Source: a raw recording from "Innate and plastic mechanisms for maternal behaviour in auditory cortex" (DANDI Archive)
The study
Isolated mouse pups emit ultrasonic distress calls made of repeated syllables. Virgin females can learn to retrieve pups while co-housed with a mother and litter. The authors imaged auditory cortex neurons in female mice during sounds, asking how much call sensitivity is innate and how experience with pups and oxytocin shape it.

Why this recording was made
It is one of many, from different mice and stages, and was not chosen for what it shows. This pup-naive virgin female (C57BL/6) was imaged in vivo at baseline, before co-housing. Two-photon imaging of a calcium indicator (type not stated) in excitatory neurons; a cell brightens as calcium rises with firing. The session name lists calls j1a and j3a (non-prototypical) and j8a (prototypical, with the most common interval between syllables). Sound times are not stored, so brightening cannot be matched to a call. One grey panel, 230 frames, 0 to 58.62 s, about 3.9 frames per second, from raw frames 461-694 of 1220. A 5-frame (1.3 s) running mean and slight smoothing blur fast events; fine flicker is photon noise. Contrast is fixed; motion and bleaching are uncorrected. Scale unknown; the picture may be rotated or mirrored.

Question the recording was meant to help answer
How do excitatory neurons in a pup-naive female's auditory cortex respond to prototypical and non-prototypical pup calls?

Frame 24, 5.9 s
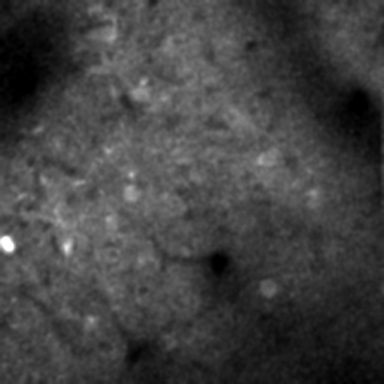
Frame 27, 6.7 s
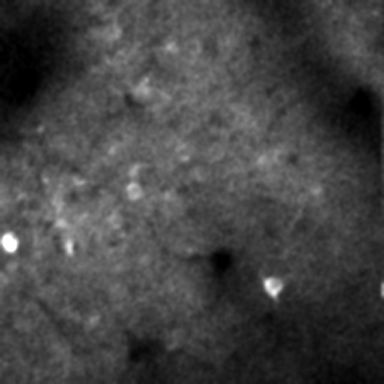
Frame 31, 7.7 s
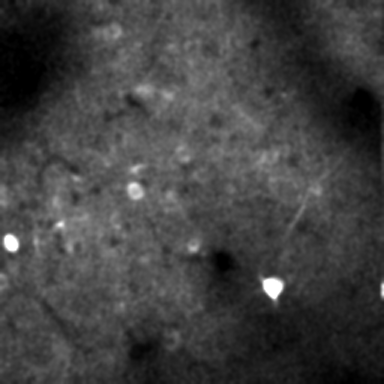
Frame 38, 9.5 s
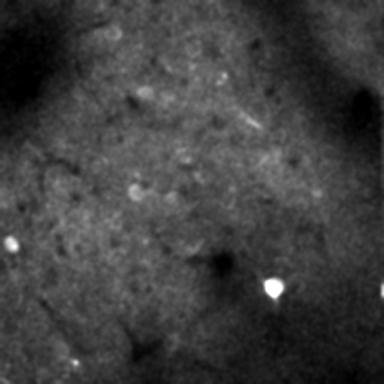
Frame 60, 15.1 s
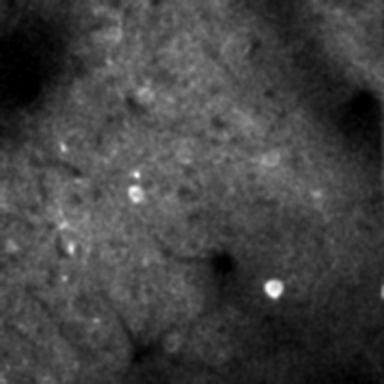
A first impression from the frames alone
Neuropil waves recur about every 10 s, and the weak wave near 56.7 s extends the series to six. My notes place the larger waves near 6.5, 15.6, 26, 36 and 47 s. The weak rise near 56.7 s, which I left out of that series, falls about 10 s after the last one. Many small structures on the left light within these waves. Candidate causes are regularly spaced sound, a slow internal arousal rhythm, or repeated body movement. Extra rises near 21, 33, 40.5, 48.9 and 51 s do not fit one clock, so a strict rhythm is unproven. The recording shows the timing; any cause is inference.

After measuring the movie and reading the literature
Ten-second brain waves probably follow a sound schedule
In one recording, six of six ten-second-spaced brightenings across a mouse's auditory cortex begin near exact multiples of 40 recorded frames, and five other recordings together favour the same grid (20 of 29 grid times rise), so they are most likely ordinary responses to sounds on a fixed schedule, although no sound log exists to prove it.

The decisive test, alignment to a stimulus log, cannot be run because none is stored; the timing below is seen, and sound as its cause is inferred.

The reader saw the neuropil brighten about every ten seconds and proposed a weak rise near 56.7 s as the sixth of the series. That holds. After registration, six of six waves are present, peaking at 6.4, 15.6, 26.1, 36.4, 46.9 and 56.6 s. The last is weakest but lifts 56% of tiles by more than 2%. The two waves tested rise within about a frame across the field, so they are synchronous brightenings. Four further peaks are off this clock.

In raw-frame numbers the rises begin near 480, 520, 560, 600, 640 and 680, multiples of 40. The recording lengths, 1,220 and 2,020 frames, are 30 and 50 blocks of 40 plus 20. This suggested sound trials of 40 frames, 10.24 s, and predicted rises at the same numbers in the other recordings.

Pooled, five other movies agree: phase 0 of 40 is the best (p=0.0012), and 20 of 29 grid times rise (p=0.027). Across periods of 25 to 80 frames, 40.0 is best in the main movie and in the other five; corrected for the search, the latter is p=0.0275, and 43.75 is close behind. Any one movie can be left out (p=0.0082 or below). The three other mice alone give p=0.029, with phase 0 ranked third. No other movie is significant alone, and two rise at half or fewer of their grid times (3/6, 2/5). The claim is therefore strong for the main movie and modest, pooled only, for the rest.

An internal rhythm should not share a phase with the frame counter across recordings. Image motion does not peak at the grid and regressing it out leaves the pooled effect (p=0.0013), although motion and neuropil correlate in some movies (r up to 0.51). Wave 1 is about one second late with a 4-pixel jump, so movement may contribute. Cells and processes light individually, against a flat light artefact; a trial-start click is not excluded. Running-mean smoothing does not create the comb (0 of 2,000 noise runs), and differing clip starts rule out an excerpting effect.

The best reading is ordinary: auditory cortex answering sounds on a fixed schedule. The nearest paper opened, PMC11538960, presents repeated ultrasonic syllables every 5 s and subtracts neuropil as contamination. The source paper could not be opened and may state the interval. What may be useful is that missing sound times seem recoverable from the frame count in these six recordings.

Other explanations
1. Free-running internal (arousal) rhythm: about 4%. It gives the main movie's spacing, but not a shared phase in absolute raw-frame number across recordings. It remains open to the extent that the cross-movie evidence is pooled and modest.
2. Repeated body movement: about 4% for the series. Image motion does not peak at the grid (main rank 27 of 40; others 9 to 25), motion and main rises correlate at r=0.12, the 560 and 640 waves occur at below-median motion, and the pooled effect survives motion regression. Against this dismissal: motion and neuropil do correlate in some movies (r=0.51 in 980918, 0.30 in 980976), and pooled motion is mildly raised just before the grid (phases 35-37). No pupil or movement log, so movement invisible as image shift is untested.
3. Device event every 40 frames (trial-start click, light or acquisition artefact): about 3%. Individual cell bodies and processes light, and size varies by place and trial, which argues against flat light but not against hearing a click. No calcium-insensitive channel exists to test it.
4. Chance: about 1%.
The off-grid rises are unexplained.

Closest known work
Nearest opened: PMC11538960 (opened, passages). Two-photon imaging of mouse auditory cortex with adult ultrasonic syllables, 10 repeats in random order at 5 s intervals; neuropil is subtracted (70%) as contamination. Same repeated-trial design; differs in age (P12-21), sounds and interval. Left as new: only the likely 40-frame schedule in these files.
Source PMC7677212 (not openable; abstract through the record): same data; whether it shows neuropil or states the interval is unknown.
PMC8387235 (opened, passages): spikes aligned to played-back pup calls in PVN or auditory cortex; no neuropil imaging in the passages seen.
PMC13321355 (opened, passages): brain-wide responses to pup calls; no periodic neuropil in the passages seen.
PMC5614559 (opened): no match for 'neuropil'.

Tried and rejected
Image drift or motion as source: rejected for most waves, not for wave 1. Travelling wave: no propagation shown in two waves. Free-period folding: main best 39-40; the other movies do not favour 40 clearly on their own, so the schedule appears only when pooled and anchored to raw frame number. The running mean (3 or 5 frames) as a source of period: white noise through the 5-frame mean never reached the main comb in 2,000 runs. Excerpting: the six clips start at six different raw frames (461, 938, 906, 716, 264, 154), so a clip-start effect cannot give a shared absolute phase. But each clip covers only five or six grid times of 30 or 50. Assigning calls to waves: not claimed, though patterns at 520 and 560 are most alike (r=0.54). Searches for the source text or a reanalysis found neither.

